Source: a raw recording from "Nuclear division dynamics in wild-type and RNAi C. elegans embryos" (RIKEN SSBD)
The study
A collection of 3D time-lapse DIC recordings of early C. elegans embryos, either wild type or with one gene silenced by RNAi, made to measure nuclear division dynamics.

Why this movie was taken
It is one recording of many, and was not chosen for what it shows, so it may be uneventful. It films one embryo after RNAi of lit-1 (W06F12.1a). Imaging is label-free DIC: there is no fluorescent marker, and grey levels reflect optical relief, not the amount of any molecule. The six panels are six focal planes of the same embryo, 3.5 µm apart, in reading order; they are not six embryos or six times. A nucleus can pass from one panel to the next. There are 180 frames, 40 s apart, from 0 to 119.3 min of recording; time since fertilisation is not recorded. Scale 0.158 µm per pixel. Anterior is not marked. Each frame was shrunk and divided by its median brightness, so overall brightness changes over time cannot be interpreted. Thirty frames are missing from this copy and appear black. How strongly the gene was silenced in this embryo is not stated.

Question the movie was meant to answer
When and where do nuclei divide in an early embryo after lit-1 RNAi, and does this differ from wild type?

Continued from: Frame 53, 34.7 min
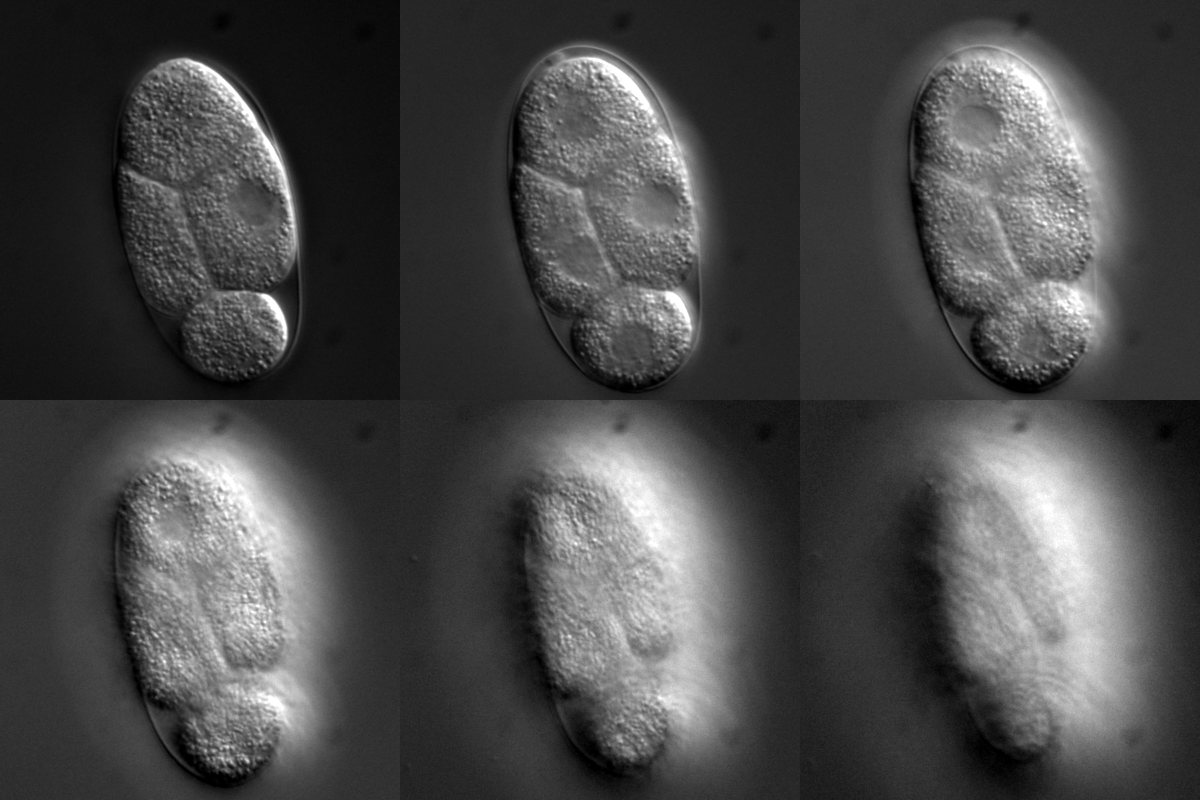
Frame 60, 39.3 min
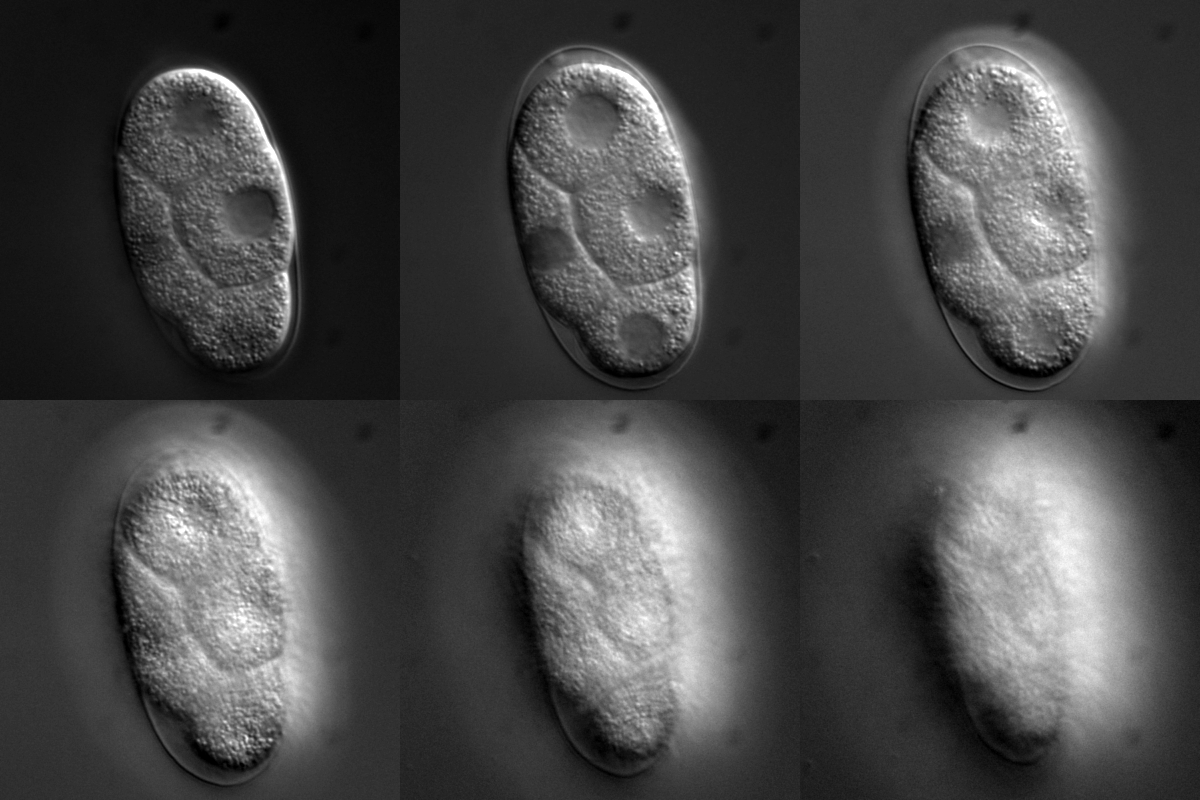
The four-cell embryo is in interphase, growing its nuclei for the next mitoses while its cells compact against one another. The ABa and ABp nuclei have enlarged and stay sharply bounded, and the EMS and P2 nuclei, diffuse before, have become crisp and remain smaller. The AB pair therefore probably still leads, but no envelope has clearly broken down.

P2 loses its rounded shape by 37.3 min and flattens broadly against ABp, while its gap with EMS and ABp closes. Falling post-cytokinetic tension, with cadherin adhesion, would produce this spreading. It also broadens P2's contact with ABp, across which the Notch ligand APX-1 on P2 specifies ABp in wild type.

The EMS nucleus drifts about 3–4 µm toward the outer, ventral flank, probably carried by its centrosomes. This is not evidence of spindle alignment, because its centrosomes are unresolved. Nothing distinguishes the embryo from wild type; the cycle most informative for LIT-1, that of E's daughters, lies two divisions ahead.

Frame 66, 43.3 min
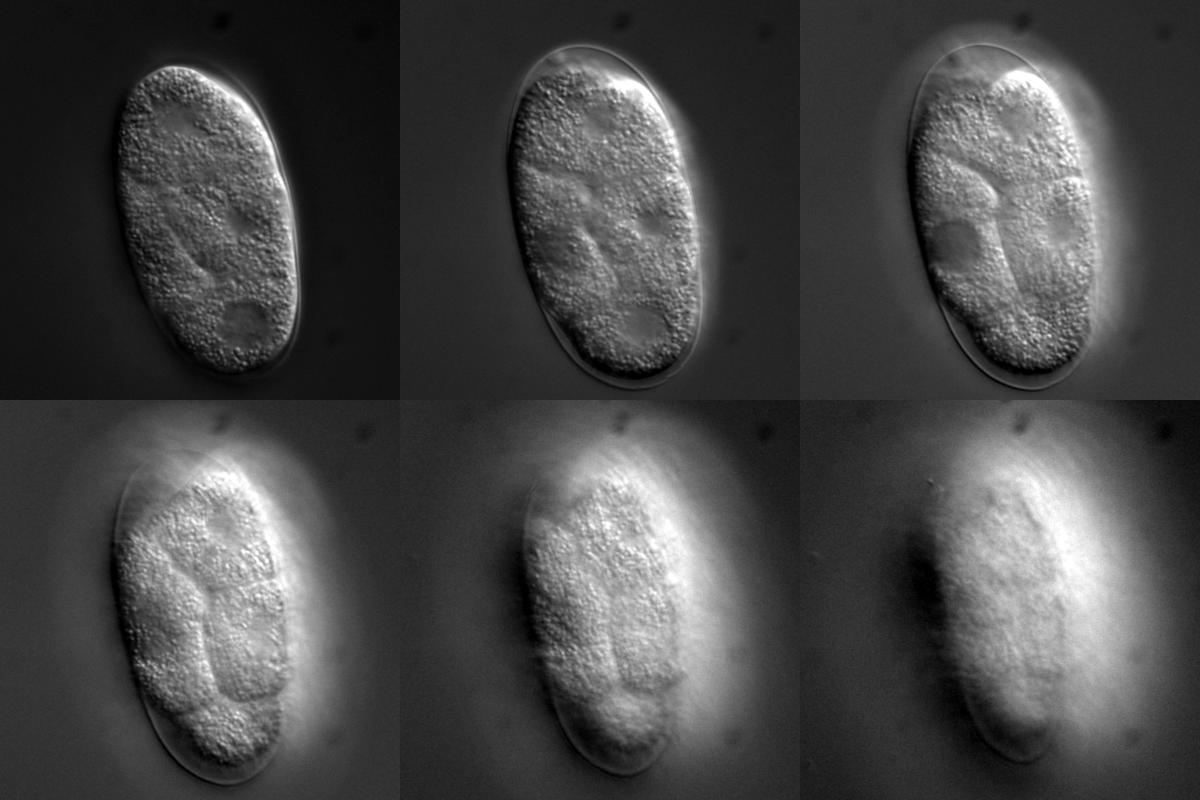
The AB pair has entered mitosis together, ahead of EMS and P2. The ABa and ABp nuclei shrink to smaller, fuzzy-edged clear areas from about 41.3 min, consistent with envelope breakdown; EMS and P2 keep recognizable nuclei at 43.3 min. The shared maternal clock and cytoplasm of sister AB cells probably explain their synchrony.

In each AB cell, the remaining clear areas recur at nearly the same position through several planes. The spindles therefore probably run mainly through the embryo's depth, the future left–right axis, though chromosomes are unresolved.

Between 42.7 and 43.3 min, the cells rearrange abruptly: the deeper part of ABa withdraws from the anterior shell on the EMS side, while its shallower part still fills it. EMS's nucleus now lies deeper and P2's shallower, suggesting a slight roll. Anaphase elongation and chiral cortical flow probably drive this skew, which begins left–right asymmetry in wild type. No completed AB furrow is visible, nor any lit-1 effect.

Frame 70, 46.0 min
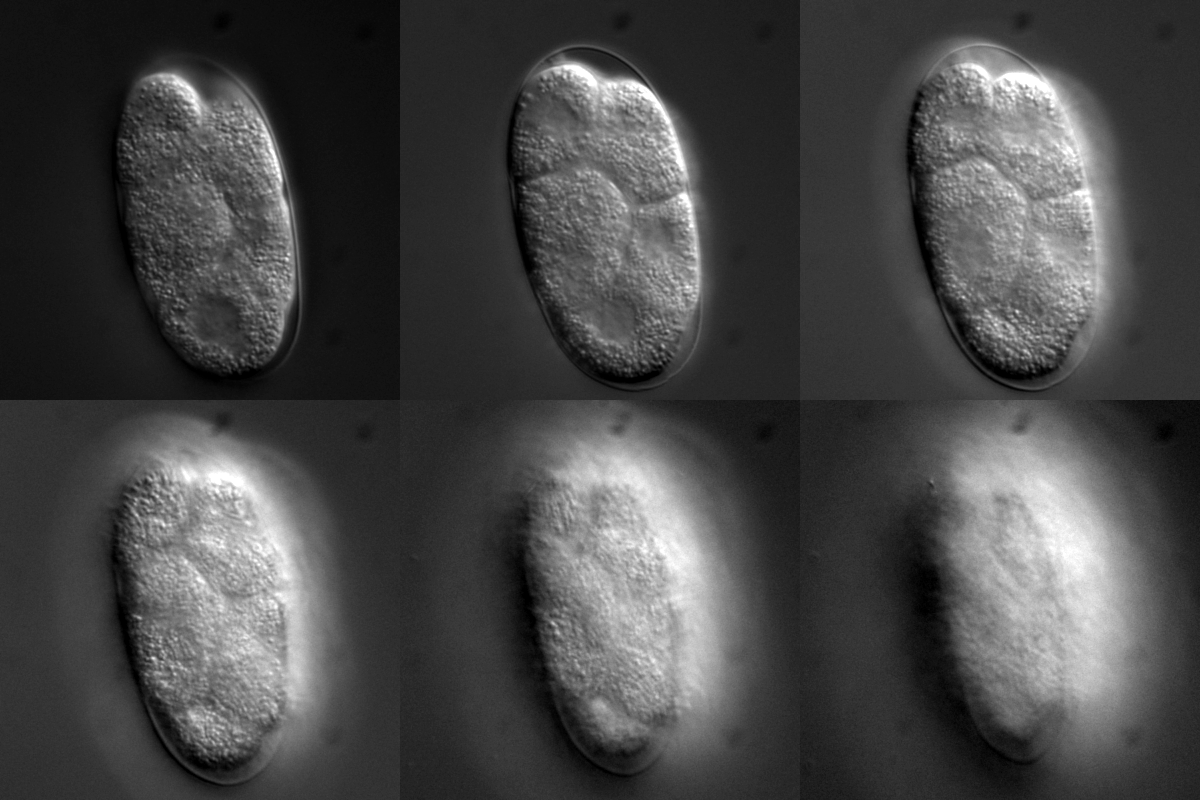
ABa has cleaved into two daughters, while EMS has probably entered mitosis and P2 still waits. At 44.0 min ABa shows only a slight anterior notch; by 46.0 min a deep cleft parts two rounded lobes through several planes, presumably ABal and ABar. The lobe nearer EMS reaches farther forward in the shallow plane, so the daughters are skewed as well as separated in depth. This fits the spindle tilt and chiral cortical flow suggested earlier. Granule-free areas in the lobes are probably reforming nuclei. ABp has probably divided too, but its daughters are not clearly resolved.

EMS's nucleus is crisp at 44.0 min and replaced by a broad, diffuse, granule-poor area at 46.0 min. Its envelope has therefore probably broken down, at least 2–3 min after the AB pair's. EMS also rounds and bulges dorsally, as mitotic cortical tension would produce; its spindle direction remains unresolved. P2 keeps its nucleus, preserving the AB, EMS, P2 order. No lit-1 effect is evident.

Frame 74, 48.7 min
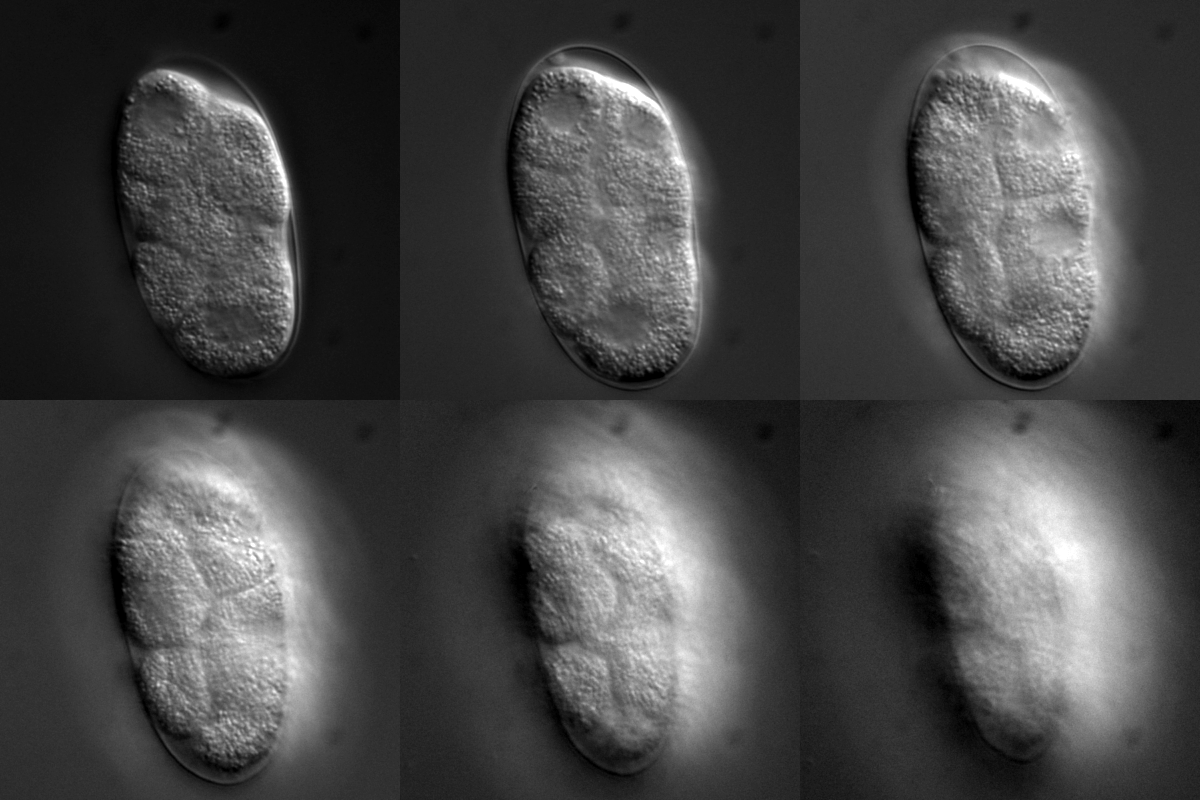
EMS is dividing along the head-to-tail axis, producing the presumed MS toward the head and E toward the tail. EMS is domed at 46.0–46.7 min, stretches along the ventral flank by 48.0 min, with a shallow notch, and by 48.7 min the notch deepens and a boundary crosses the cell in deeper planes. Closure is less certain in shallower planes. This orientation fits P2's Wnt and Src signals aligning the spindle, although the spindle itself is unresolved. In other work LIT-1 acts mainly on the daughters' fates, so a normal division here does not exclude knockdown.

The ABa daughters have rebuilt round nuclei and their anterior cleft has flattened, consistent with falling cortical tension. A clear nucleus also marks at least one probable ABp daughter.

P2's nucleus is broader and less sharply bounded by 48.7 min, so P2 may be entering mitosis last, as in wild type. E itself normally divides soon after MS, so the LIT-1-dependent difference belongs to the next generation: in wild type the two E daughters take 40–42 min against 22–24 min for the MS daughters [PMC4152275].

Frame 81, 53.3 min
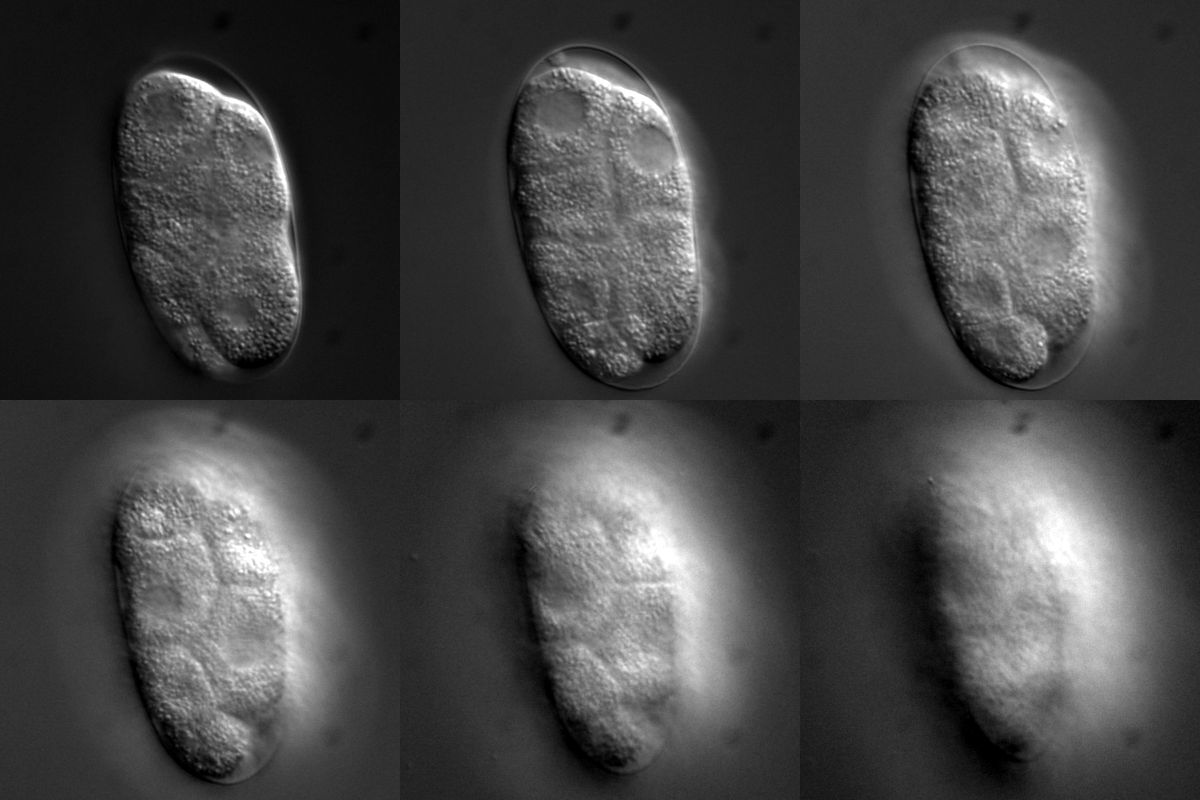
P2 has divided last, into a larger dorsal cell, presumably C, and a smaller granular cell at the posterior pole, presumably P3, which should bring the embryo to eight cells, though not every one is resolved. P2's clear area broadens and blurs through 50.7 min, consistent with mitosis. By 51.3 min a deep cleft separates its daughters, so cleavage came about 2–3 min after EMS's. P3 remains rounded and abuts E, as cortical tension after cytokinesis would produce. In wild type, P2 reverses its PAR polarity so that P3 forms on the E side; the unequal cut and P3's position fit this, but PAR domains are unseen.

E rebuilds a round nucleus from about 50 min, and C's is visible by 53.3 min. A deeper clear area probably marks the MS nucleus, while the AB descendants' nuclei enlarge toward their next mitosis. MS and E show no renewed division, and the E-daughter cycle that would test LIT-1 has not begun.

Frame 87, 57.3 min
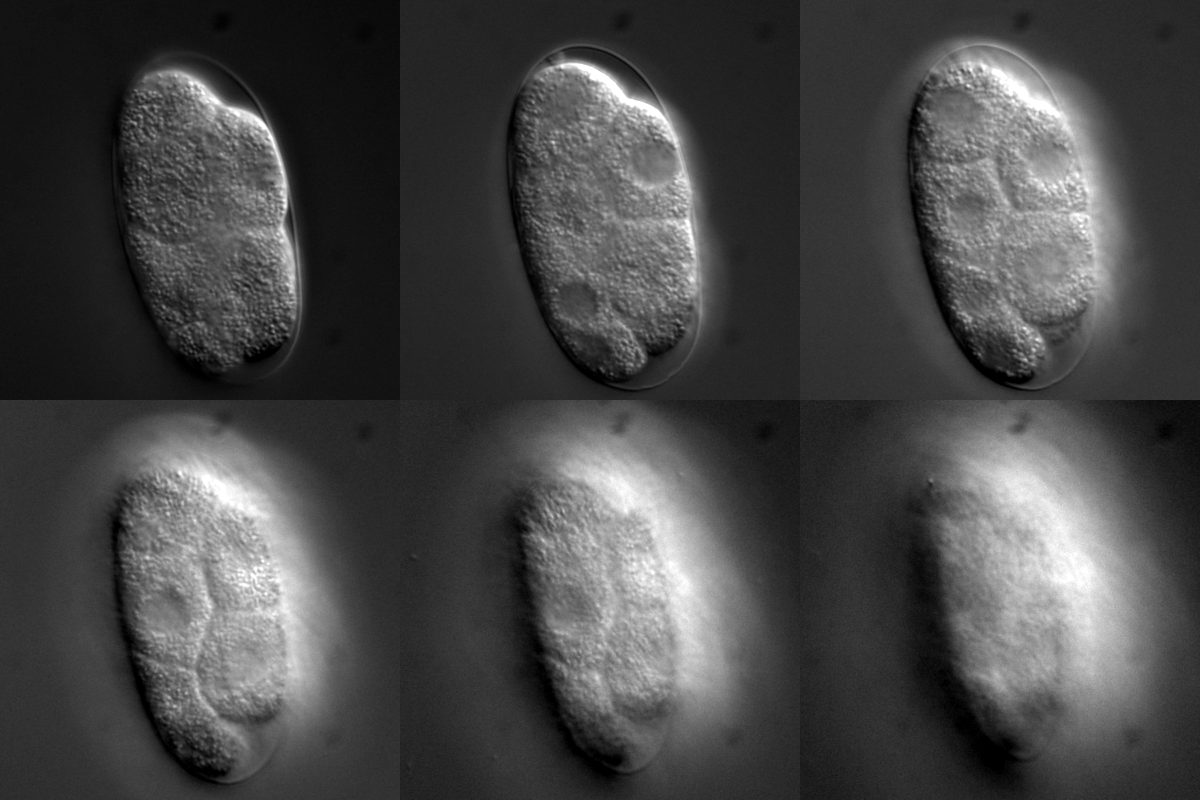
The AB descendants are finishing interphase while the eight-cell embryo rearranges within its shell. One probable ABp daughter, on the dorsal flank, has a large, crisp nucleus at 55.3–56.0 min that becomes broader and less sharply bounded by 57.3 min. It may be starting envelope breakdown, about 14 min after the AB pair's mitosis, but this is not yet clear. Both probable ABa daughters keep their nuclei, and the cleft between them has deepened, consistent with rounding as cortical tension rises, or with a shift in depth.

MS and E retain distinct nuclei, which have moved shallower, while the trailing ABa daughter's nucleus has moved deeper. These opposing shifts suggest cells sliding past one another, probably through cortical flow and changing adhesion. P3 becomes less domed and lies more smoothly against E, as its tension after cytokinesis falls.

The presumed C nucleus leaves the shallowest plane, which need not mean mitosis. E is still in interphase, as expected whether or not LIT-1 is depleted.

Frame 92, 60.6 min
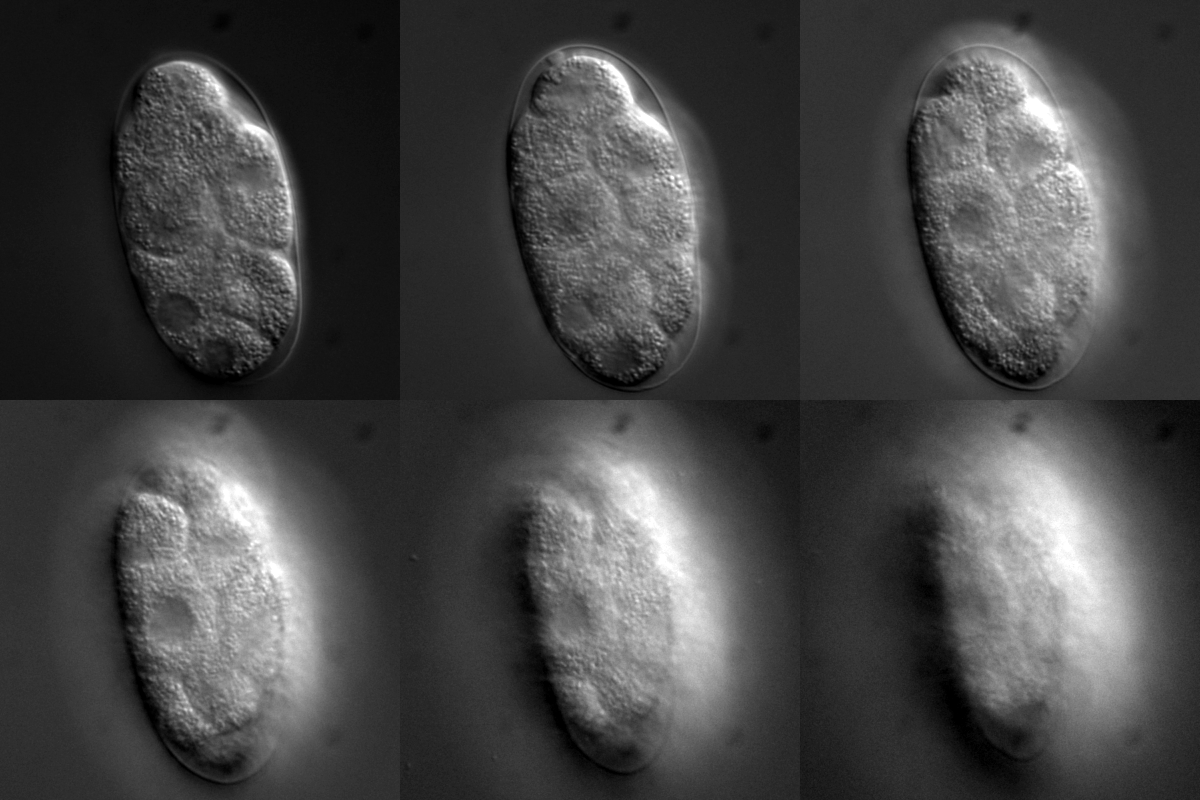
The four AB descendants have gone through mitosis nearly together, and several have already cleaved, starting the 8-to-12-cell transition. The dorsal-flank nucleus is indistinct by 58.0–58.7 min and the anterior ABa nucleus fades by about 59.3 min, consistent with envelope breakdown. By 60.6 min new boundaries cut the anterior half, and a deep cleft isolates a rounded cell in deeper planes, where cortical tension probably remains high. The AB cycle thus lasts roughly 15–17 min, although not all eight daughters are resolved.

The presumed MS and E nuclei stay round and distinct, so these cells still lag AB, as in wild type. E's and P3's nuclei have moved about one plane shallower, and dorsal cells now press closer to P3, partly filling the posterior gap. Spindle elongation and rounding in AB cells probably displace these neighbours.

No lit-1 effect is visible yet, and none is expected until E's daughters form.

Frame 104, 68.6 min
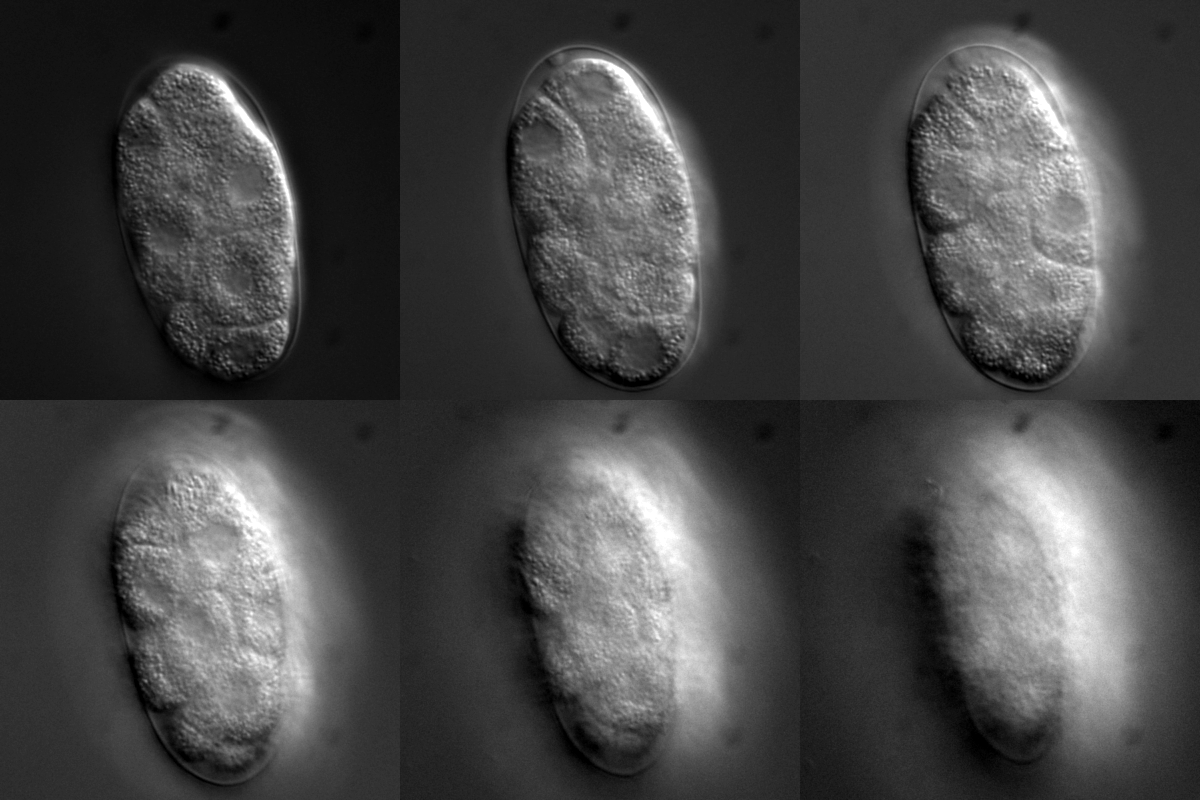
The AB descendants return to interphase while MS and then E take their turn in mitosis. By 66.0–68.6 min round nuclei have reappeared in several cells of the anterior and dorsal regions, and the anterior cells fill their gaps in the shell again, probably as cortical tension falls and adhesion spreads their contacts.

The presumed MS nucleus, crisp at 62.0 min, is only a diffuse clear area by 64.6 min and gone by 66.0 min, consistent with envelope breakdown. E's nucleus is still large and distinct at 66.0 min, softens at 66.7 and is lost by 67.3 min. E therefore enters mitosis about 2 min after MS, as expected in wild type. A notch deepens on the ventral flank at about 67.3 min, just ahead of E, where MS cytokinesis or E's mitotic rounding could cause it. By 68.6 min a second notch farther back cuts off a small granular lobe beside P3, probably E cleaving into a front daughter, Ea, and a rear one, Ep.

P3 retains its nucleus at the pole, keeping the germline precursor slowest. This lag gives no sign of lit-1 loss; the timing of E's daughters is the stronger test.

